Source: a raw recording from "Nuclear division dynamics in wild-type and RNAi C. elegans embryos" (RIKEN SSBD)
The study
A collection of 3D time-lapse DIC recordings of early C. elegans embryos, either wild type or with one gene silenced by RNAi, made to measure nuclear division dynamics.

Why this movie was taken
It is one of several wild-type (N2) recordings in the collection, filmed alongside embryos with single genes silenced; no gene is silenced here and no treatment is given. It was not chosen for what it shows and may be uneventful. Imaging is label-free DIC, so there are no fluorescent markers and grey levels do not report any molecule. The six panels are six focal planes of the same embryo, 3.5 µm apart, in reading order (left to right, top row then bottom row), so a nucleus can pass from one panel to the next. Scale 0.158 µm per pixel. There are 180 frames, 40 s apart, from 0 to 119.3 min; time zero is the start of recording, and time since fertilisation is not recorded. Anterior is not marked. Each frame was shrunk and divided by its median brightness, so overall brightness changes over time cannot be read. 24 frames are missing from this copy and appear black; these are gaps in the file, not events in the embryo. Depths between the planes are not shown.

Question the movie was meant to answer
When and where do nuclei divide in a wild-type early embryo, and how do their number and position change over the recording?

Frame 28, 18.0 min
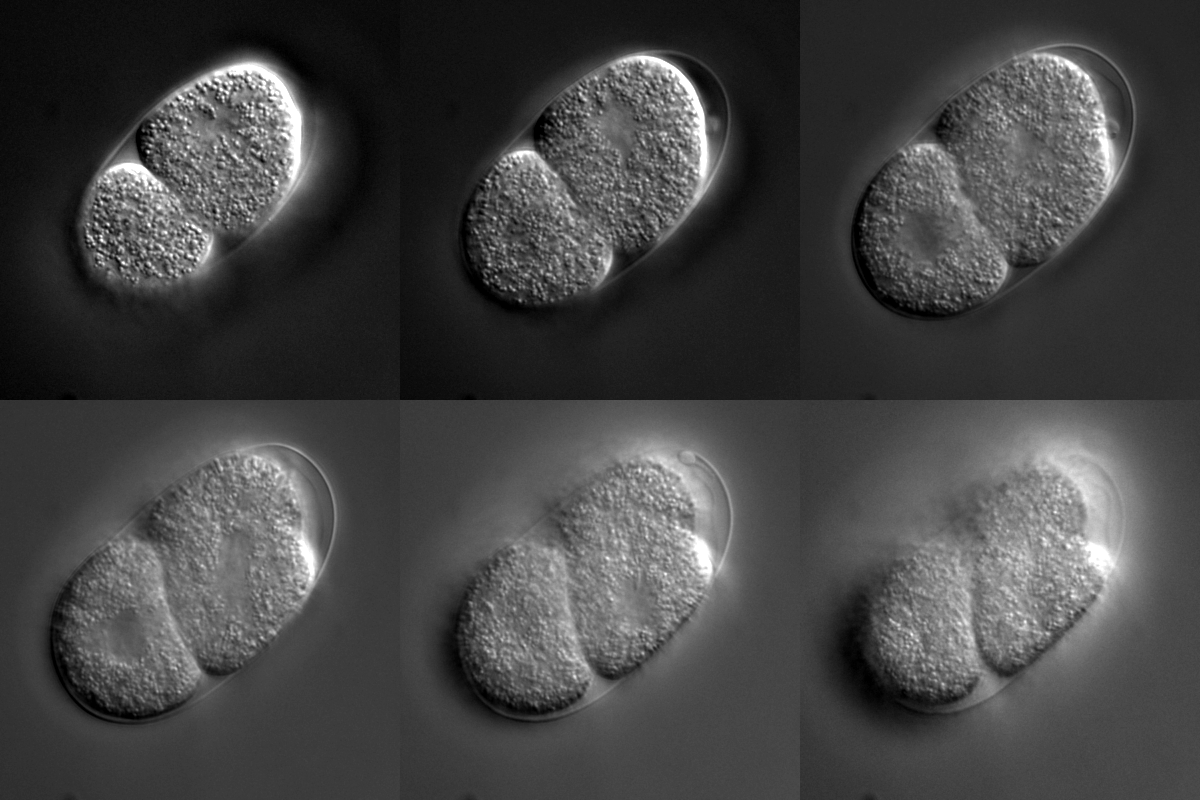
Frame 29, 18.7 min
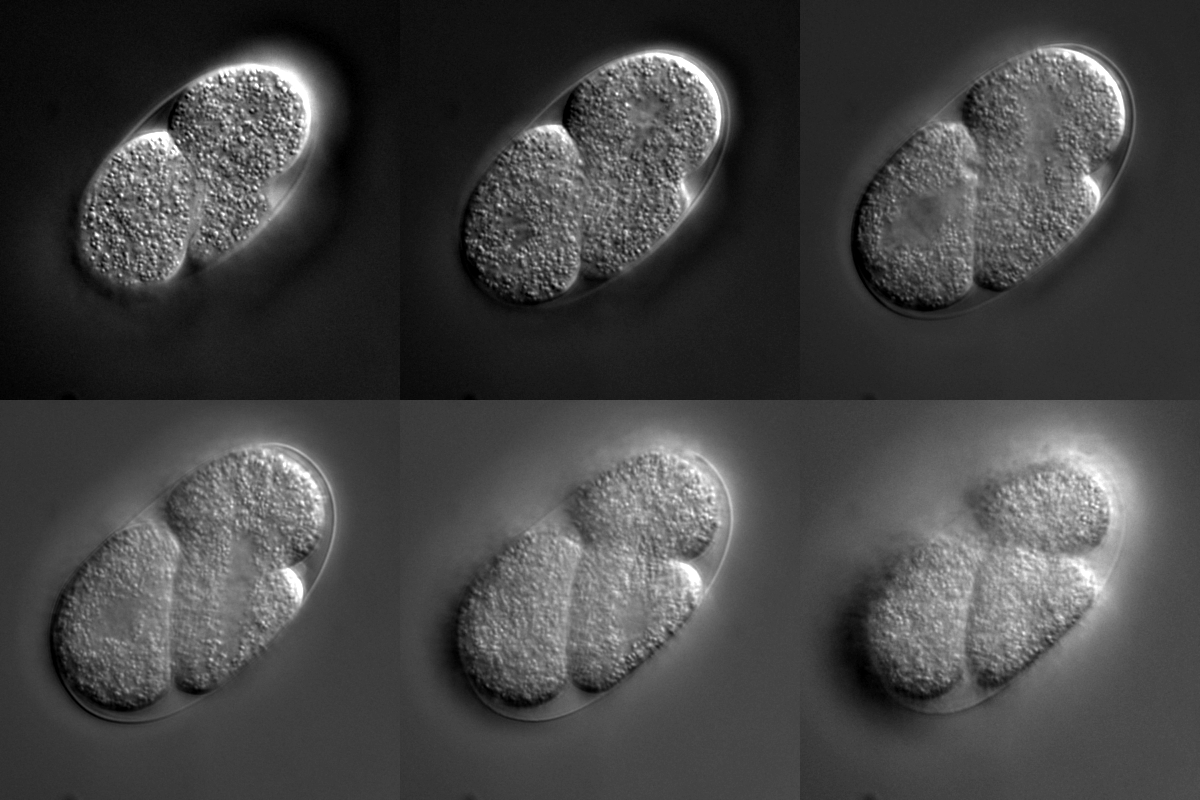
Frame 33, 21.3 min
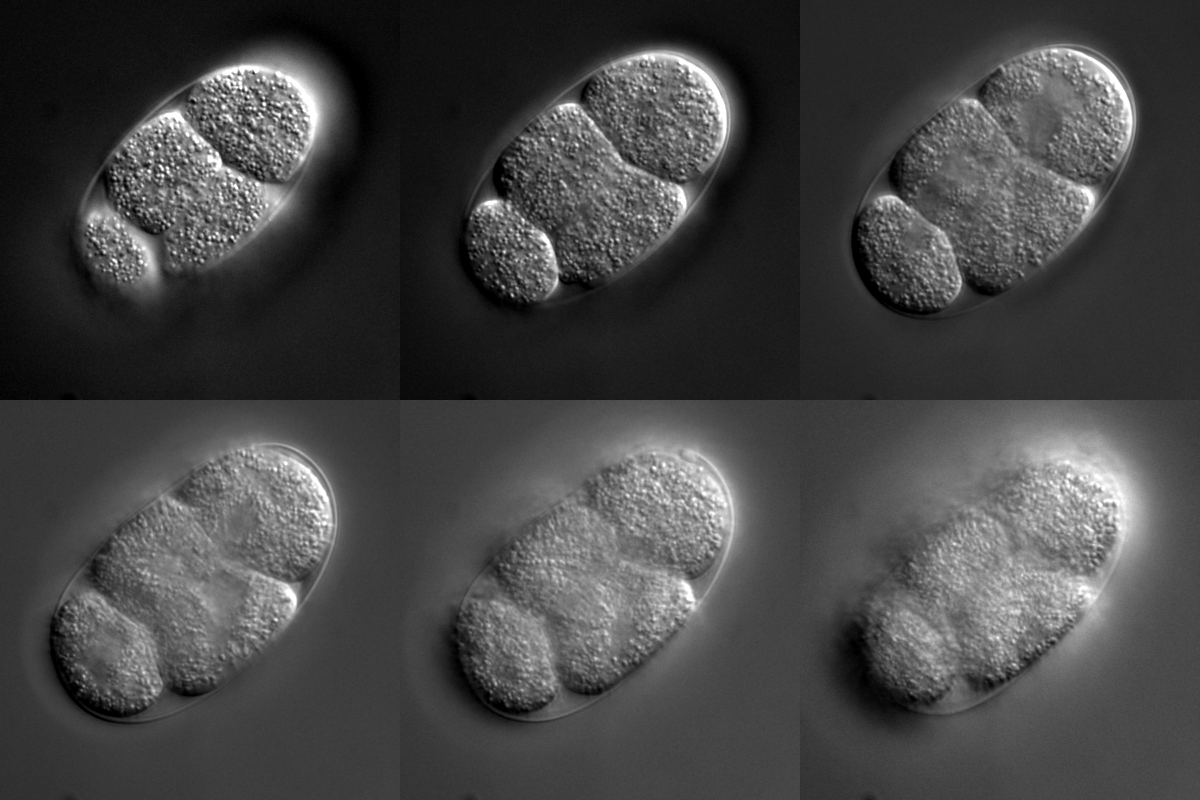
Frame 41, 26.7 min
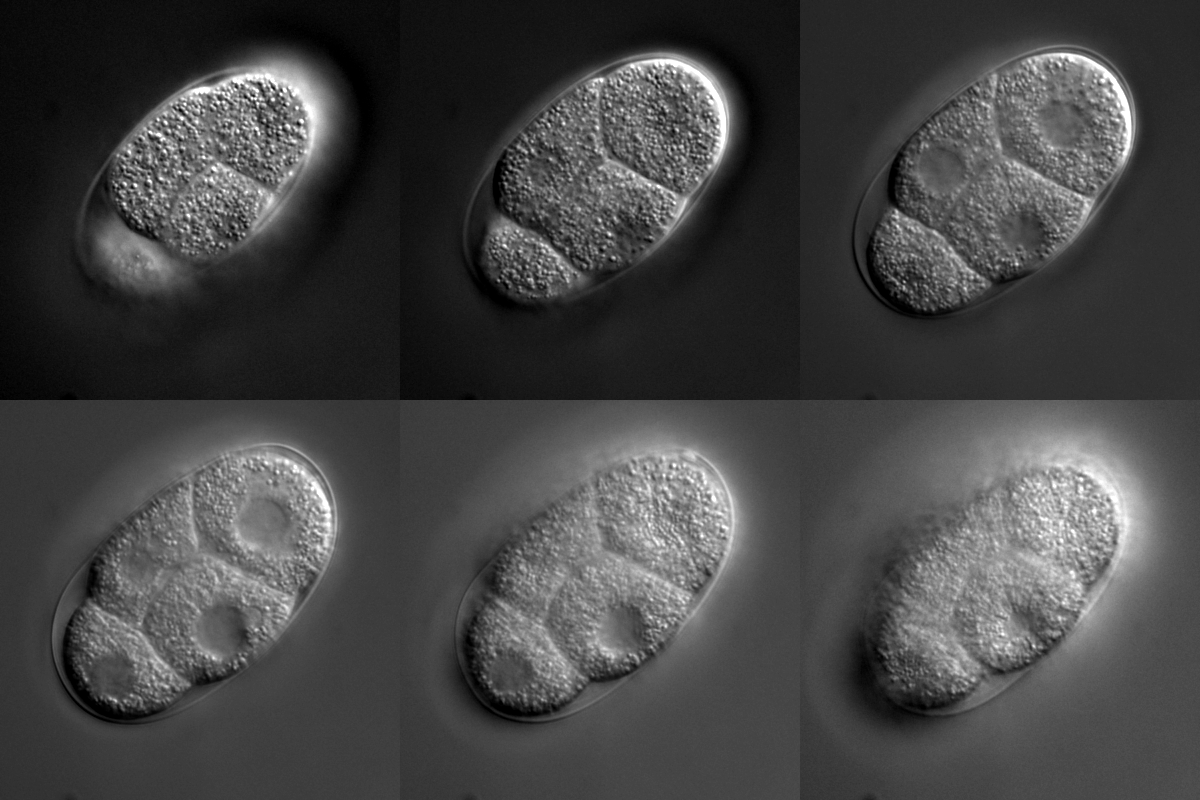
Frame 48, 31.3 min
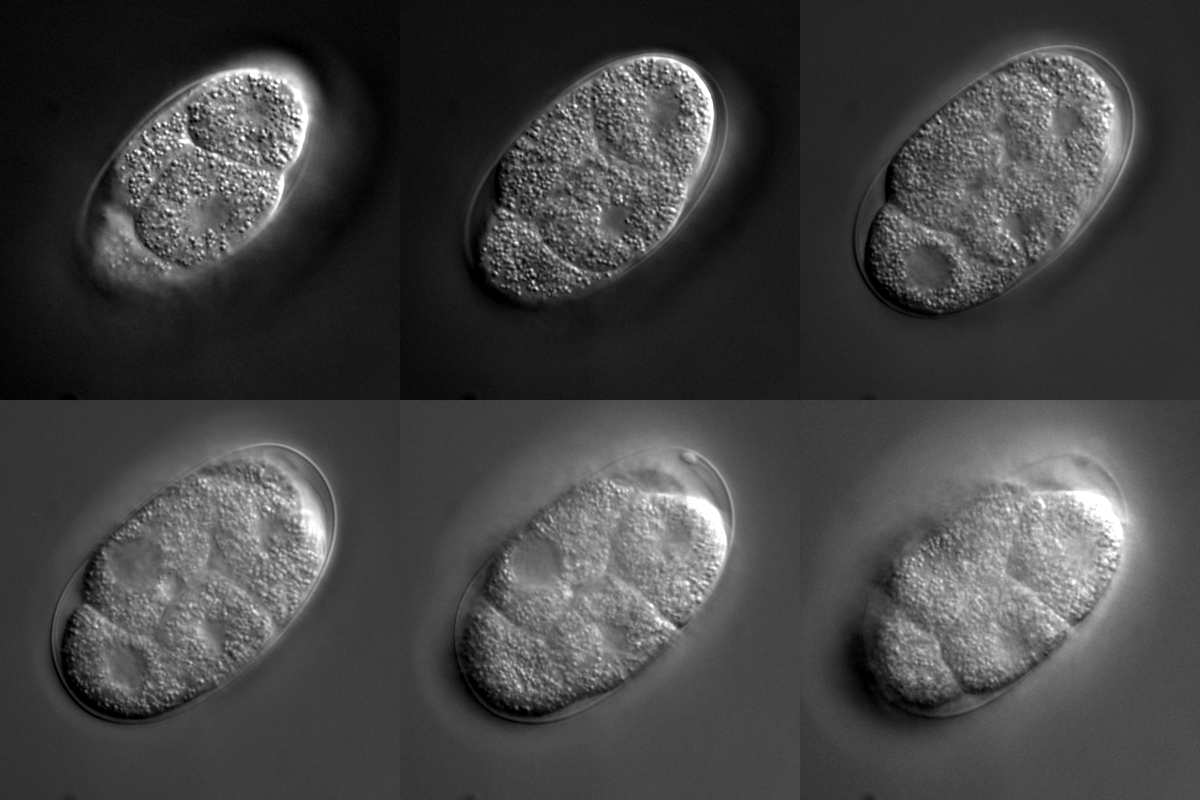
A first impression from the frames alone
Somatic cycle lengths may follow birth time more than lineage. Put together, the division times in the notes suggest one curve. Approximate intervals between divisions are: AB daughters 14 min (born about 18 min), EMS 15 (born 21), AB granddaughters 14 (born 32), MS/E about 17 (born 35), C 18 (born 39), eight AB cells 16 (born 46), MS daughters about 19 (born 53), C daughters 23 (born 57), sixteen AB cells 24 (born 62), probable C granddaughters 28 (born 80) and 32 AB cells 26 (born 86). Cells born at similar times have similar cycles even when their lineage and generation differ. P2 (18 min), P3 (about 26 min) and the E daughters (about 40 min) lie above the curve. This would fit a slowdown shared by the whole embryo, such as depletion of a maternal factor or a rising nuclear-to-cytoplasmic ratio, with extra delays added in the germline and gut lineages. In other embryos, lineage-specific relations between cell volume and cycle length are known, and volume also falls with time, so the two explanations are confounded here. Several identities and times, especially for MS and C descendants, are inferred.

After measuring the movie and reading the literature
Early worm cell cycles lengthen; cause unresolved
In three normal worm embryos, body cells born later generally take longer to divide, close to one rising curve, but C cells were about 1 to 2 minutes slower than AB cells born later, and these movies cannot tell a shared clock from cell size or lineage.

What could not be tested comes first. Separating a shared clock from cell size or lineage state needs cell volumes, altered egg size or ploidy, and fuller tracing. None was possible here, so the cause of the pattern is untested in these movies.

The pattern itself is largely there. I read division times from all six planes in the main movie and two other wild-type embryos, with a few late times from motion peaks. AB cycles ran about 13, 15, 17, 24 and 27 minutes over successive rounds; MS took 17-18, C 18-19, MS daughters 19-20 and C daughters 24. A fourth embryo showed the same AB lengthening by motion alone. The reader's later MS and C intervals were not verified.

Is there one curve? For the idea: a single flexible rising curve of cycle length on birth time predicts a left-out embryo to 0.92 minutes, far better than generation (2.00), and is not rejected at any timing error that I tried. Against it: C, born 6.7-8.4 minutes before the eight AB cells, has the longer cycle in 3 of 3 embryos, by 1.7 minutes on average. That holds if readings are good to about 0.7 minutes, but not at 1 minute. MS shows a smaller difference that includes zero. Offsets of 2-3 minutes for MS, C and C daughters against a straight-line AB curve depend on interpolating across times when no AB cell is born. Adding lineage lowers the error modestly, to 0.72. MS daughters sit on the AB curve.

Sampling matters: frames are 40 s apart and black frames fall beside several MS and C readings. This could produce part of the C and MS offsets, but not the doubling of cycle length. Birth time is also a sum of earlier cycles, so it is not an independent predictor.

Published work points away from a purely shared clock. Intervals lengthen in all founder lineages and scale with volume by lineage-specific powers (PMC4309120, checks, the nearest paper). Equalising the first cleavage speeds P1 descendants without significantly changing AB timing (PMC7972452). Some fate-transformed lineages take the timing of the new fate, though most do not (PMC10763962). The long E-daughter cycle depends on wee-1.1 (PMC4152275).

I conclude that birth time is a good description for the somatic cells counted, in three embryos, and that lengthening is known. That a shared slowdown causes it is neither shown nor excluded here; I put it at about 12% as the main cause. The dataset's own paper was not found.

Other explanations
(a) Embryo-wide slowdown with extra delay only in germline and gut (the reader). For: one curve not rejected, birth time far better than generation (0.92 vs 2.00). Against: C above later-born AB8, 3 of 3, marginal; equalised embryos change P1 but not AB timing; some lineages that change fate adopt the new fate's timing, though most transformed lineages did not (PMC10763962). About 12% as the main cause; a partial shared component is more open.
(b) Volume alone, one relation for every lineage. For: later cells are smaller (established knowledge). Against: lineage-specific exponents. Not separable from lineage state here; about a third of the 75%.
(c) Timing or identity error produced the C and MS offsets. For: offsets are 1-3 min against 40 s sampling, with black frames beside several readings, and intervals reach zero at 1 min error. Against: same sign in 3 of 3. About 25% for the offsets; it cannot produce the overall lengthening from 13 to 27 min.
(d) A stage-specific AB slowdown between the eight- and sixteen-AB rounds: seen in 3 of 3 (and by motion 16.7 to 25.3 in 030303_01), cause untested.

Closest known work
Nearest: PMC4309120 (opened). Wild-type DIC at 25 C; text says intervals 'increase gradually in all the founder cell lineages', and the Figure 1A caption describes division timing by cell and generation, so that figure probably shows the trend. Same lengthening; differs in explaining it by volume with lineage classes. Left as new here: only the descriptive comparison of birth time with generation and lineage in 3 embryos; I did not find that plot in the passages read.
PMC7972452 (opened in passages): equalised AB/P1; P1 descendants faster, AB timing not significantly changed.
PMC10763962 (opened): founder lineages have distinct cycle patterns in 21 wild-type embryos; warns birth time is a sum of earlier cycles.
PMC4152275 (opened in passages): E daughters about 42 min, shortened to 32 in wee-1.1 mutants; covers the gut exception.
PMC5571195 (opened in passages): volumes and unequal divisions; no matching analysis in those passages.
PMC7721714, PMC10070942, PMC9641140, PMC4501849: seen in searches, not opened.

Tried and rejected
My first draft claimed that the one-curve idea fails. That relied on straight-line interpolation of AB and on a quadratic birth-time model that misfitted AB8 by 2.4 min (RMSE 1.54). With a flexible curve birth time does much better (0.92) and one curve is not rejected, so I withdrew the claim. Motion peaks alone for MS/C: small, and unreliable beside black frames. MS and C granddaughters: not traceable with confidence. Late sheets of 030207_02 and 030303_01: picture limit reached. No volumes attempted from planes 3.5 um apart. One literature search gave nothing relevant. Gaps: 24, 18, 25 and 19 black frames per movie. No projection or averaging was used for reading; nuclei were followed through all six planes.

